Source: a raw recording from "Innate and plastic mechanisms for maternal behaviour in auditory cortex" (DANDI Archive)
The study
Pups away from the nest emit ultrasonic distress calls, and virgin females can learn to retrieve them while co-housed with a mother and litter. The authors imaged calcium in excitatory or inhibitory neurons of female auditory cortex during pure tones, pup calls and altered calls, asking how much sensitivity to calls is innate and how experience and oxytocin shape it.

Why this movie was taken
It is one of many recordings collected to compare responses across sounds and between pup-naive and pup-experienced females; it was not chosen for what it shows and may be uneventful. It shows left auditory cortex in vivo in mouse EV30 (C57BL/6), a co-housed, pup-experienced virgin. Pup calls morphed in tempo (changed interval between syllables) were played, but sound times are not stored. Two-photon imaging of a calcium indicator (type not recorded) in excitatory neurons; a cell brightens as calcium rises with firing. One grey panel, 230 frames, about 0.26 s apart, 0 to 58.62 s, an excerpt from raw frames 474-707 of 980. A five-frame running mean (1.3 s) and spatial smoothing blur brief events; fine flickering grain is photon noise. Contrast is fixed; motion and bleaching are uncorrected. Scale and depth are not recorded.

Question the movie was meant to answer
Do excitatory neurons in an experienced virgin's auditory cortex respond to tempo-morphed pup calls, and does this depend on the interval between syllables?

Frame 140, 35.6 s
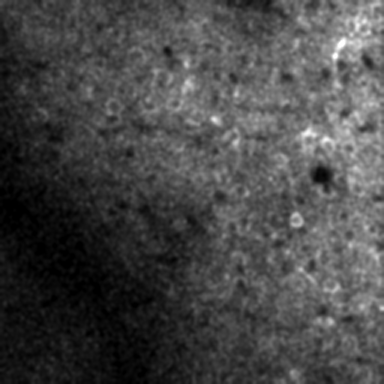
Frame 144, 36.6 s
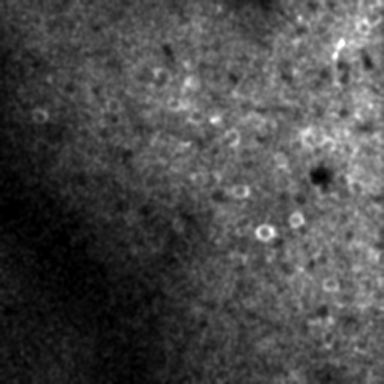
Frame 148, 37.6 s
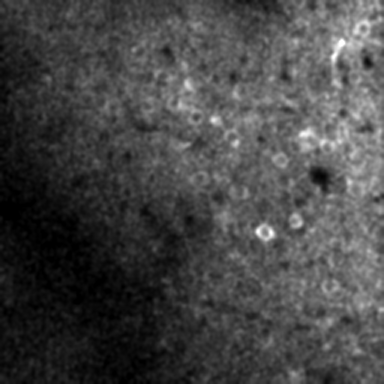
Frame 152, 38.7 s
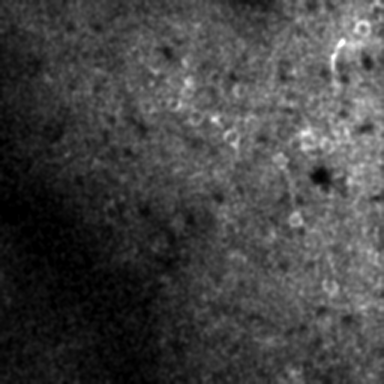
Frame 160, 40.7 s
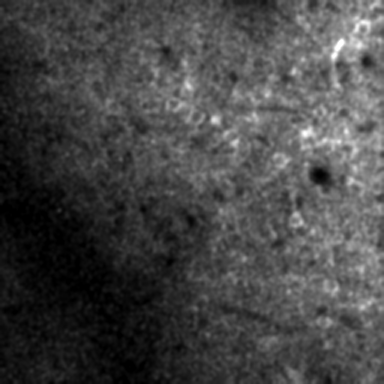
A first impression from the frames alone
Separated excitatory cells and a neurite light in sequence, not together, during the largest event. Seen: a thin beaded process and a faint ring left of the large vessel are already visible at 35.6 s, several rings are up by 36.1 to 36.6 s, and the brightest neuron turns on only at about 36.3 s and peaks at 37.1 to 37.4 s while the others fade. Neuropil rises by about 11 percent in the lower right and less elsewhere. Indicator-poor nuclei stay dark, as cytoplasmic calcium entry would give. Inference: recruitment spread over roughly half a second to a second, which could be cells following different syllables of a call train, recurrent spread, or an internally generated burst. This is the best candidate for a call response in the excerpt.

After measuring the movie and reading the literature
Two activity pulses, not one spreading sequence
In one mouse's hearing cortex, five spots that seemed to light one after another lit in two separate pulses about a second apart, two in the first, two in the second and one in both, and this cannot be tied to the pup calls being played.

What cannot be tested comes first. Sound times are absent, so no response to calls can be claimed; there is no calcium-insensitive channel, so axial motion is only indirectly checked; and the source paper could not be opened.

The first reader saw cells and a process light in succession near 36 s. They do light, and not together. But the movie is a five-frame running mean, which makes every brief event last at least five frames and begin two frames early. Undoing it shows two separate pulses. In frames 141-142 the right-half background rises while an X-shaped process, the up-left ring and a soma near the shaded side turn on. In 143-144 the background is back at baseline. In 145-146 it rises equally, and the brightest soma and another soma switch on, with the ring again. Of five sites, two are significant only in pulse 1, two only in pulse 2, one in both. All 8 right-half tiles show the pair, 6 of 8 significantly; none of 8 on the left does significantly. Single events added to the real trace never reproduced the dip (0 of 105 for each of eight variants). A two-pulse simulation came closer but reached the observed depth in only 7.9% of runs.

The neural reading is an inference. Somata decay over several frames, ring centres stay dark, and at most 2 of 52 stable structures change at a pulse frame. Against it, a focus-sensitive index is slightly above its 95th percentile at frames 142 and 146, template gain is +2.3 sd at 142, and a 0.5-0.7 px shift follows at 147-149. A small movement may therefore accompany the event, and the two-frame process is the least secure element.

Two other recordings share this field. None of four tested sites is active in either, although the detector finds 39 and 34 transients there. Closely spaced pulses occur in one of five other movies, from the same mouse during pitch-shifted calls, as a train of four. Its pulses share few sites, but how few depends on threshold: one of six pairs at z>7, three of six at z>5.

Individual syllables are an unlikely cause, because reported intervals are 75-375 ms. Two calls, onset and offset, arousal or a spontaneous burst remain open. A search for a common trial period failed (p 0.67). Variable sparse ensembles, with and without sound, are known in mouse auditory cortex (PMC6737089). This is one example in one mouse; its main lesson is that averaging blurred two pulses into an apparent chain.

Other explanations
1. One graded sequence or recurrent spread over 0.5-1 s (reader). Against: the background returns to baseline in between; no single-event shape reproduced the dip. Within pulse 1 the process begins in frame 141, ring and left soma in 142, but they lie on different raster rows and scan direction is unknown, so a common onset is possible. About 0.1.
2. Cells following different syllables. Against: reported intervals 75-375 ms, shorter than the ~1 s gap. About 0.05. Another call-evoked origin (two calls, onset and offset): about 0.25, untestable without sound times.
3. Axial motion. For: focus indices raised at 142 and 146, later shift, very brief process. Against: 50 of 52 stable structures within 3 sd at each of those frames; somata decay. About 0.15 for the whole, more for the process.
4. Averaging artefact. The running mean made the apparent half-second overlap and the early times, but not the events or their separation. Rejected for the events, accepted for the look of a chain.
5. Locked to a 40-frame trial, guessed from file lengths: best phase p 0.67 over six movies; a phase chosen after looking p 0.05. Not supported.

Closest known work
Nearest opened: PMC6737089 (passages), two-photon imaging of mouse A1 pyramidal cells; spontaneous and tone-evoked ensembles highly variable in size. Same: brief ensembles of excitatory cells with or without sound. Differs: tones, many fields, statistics. Left as new: only this example, a pulse pair about 1 s apart with 1 of 5 sites shared, under call playback; I saw no passage on that, but did not read the whole paper.
PMC7459331 (opened, passages): distinct sparse A1 cells for each trained sound, in timed repeated trials.
PMC8387235 (opened, passages): photometry and single units in virgin auditory cortex; no cell-resolved imaging in passages seen.
Abstract only: PMC6968873 (correlated spontaneous activity), PMC6017807 (coordinated ensembles, rat), PMC8057817 (OFF responses, a lead for onset/offset).

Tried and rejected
- Recovering sound times by a 40-frame fold: p 0.67.
- Same four sites in two aligned recordings: none active; the same detector finds 39 and 34 transients there, so the negative counts. The site at (184,145) was not tested there.
- Single-event waveforms: fits in a check gave rms 10.5 (plateau), 8.0 (one decay), 4.5 (two decays, more free amplitude); dip tests in checks.
- Membership in the four-pulse train of rec_15980536: at z>7, 1 of 6 pulse pairs shares a site; at z>5, 3 of 6, with 5 negative sites in the last pulse. Direction agrees, but it is threshold-dependent.
- Raster-row timing to order cells within a pulse: scan direction unknown.
- First masks at (366,343) and (196,145): nothing; the latter was off target, the soma is at (184,145).

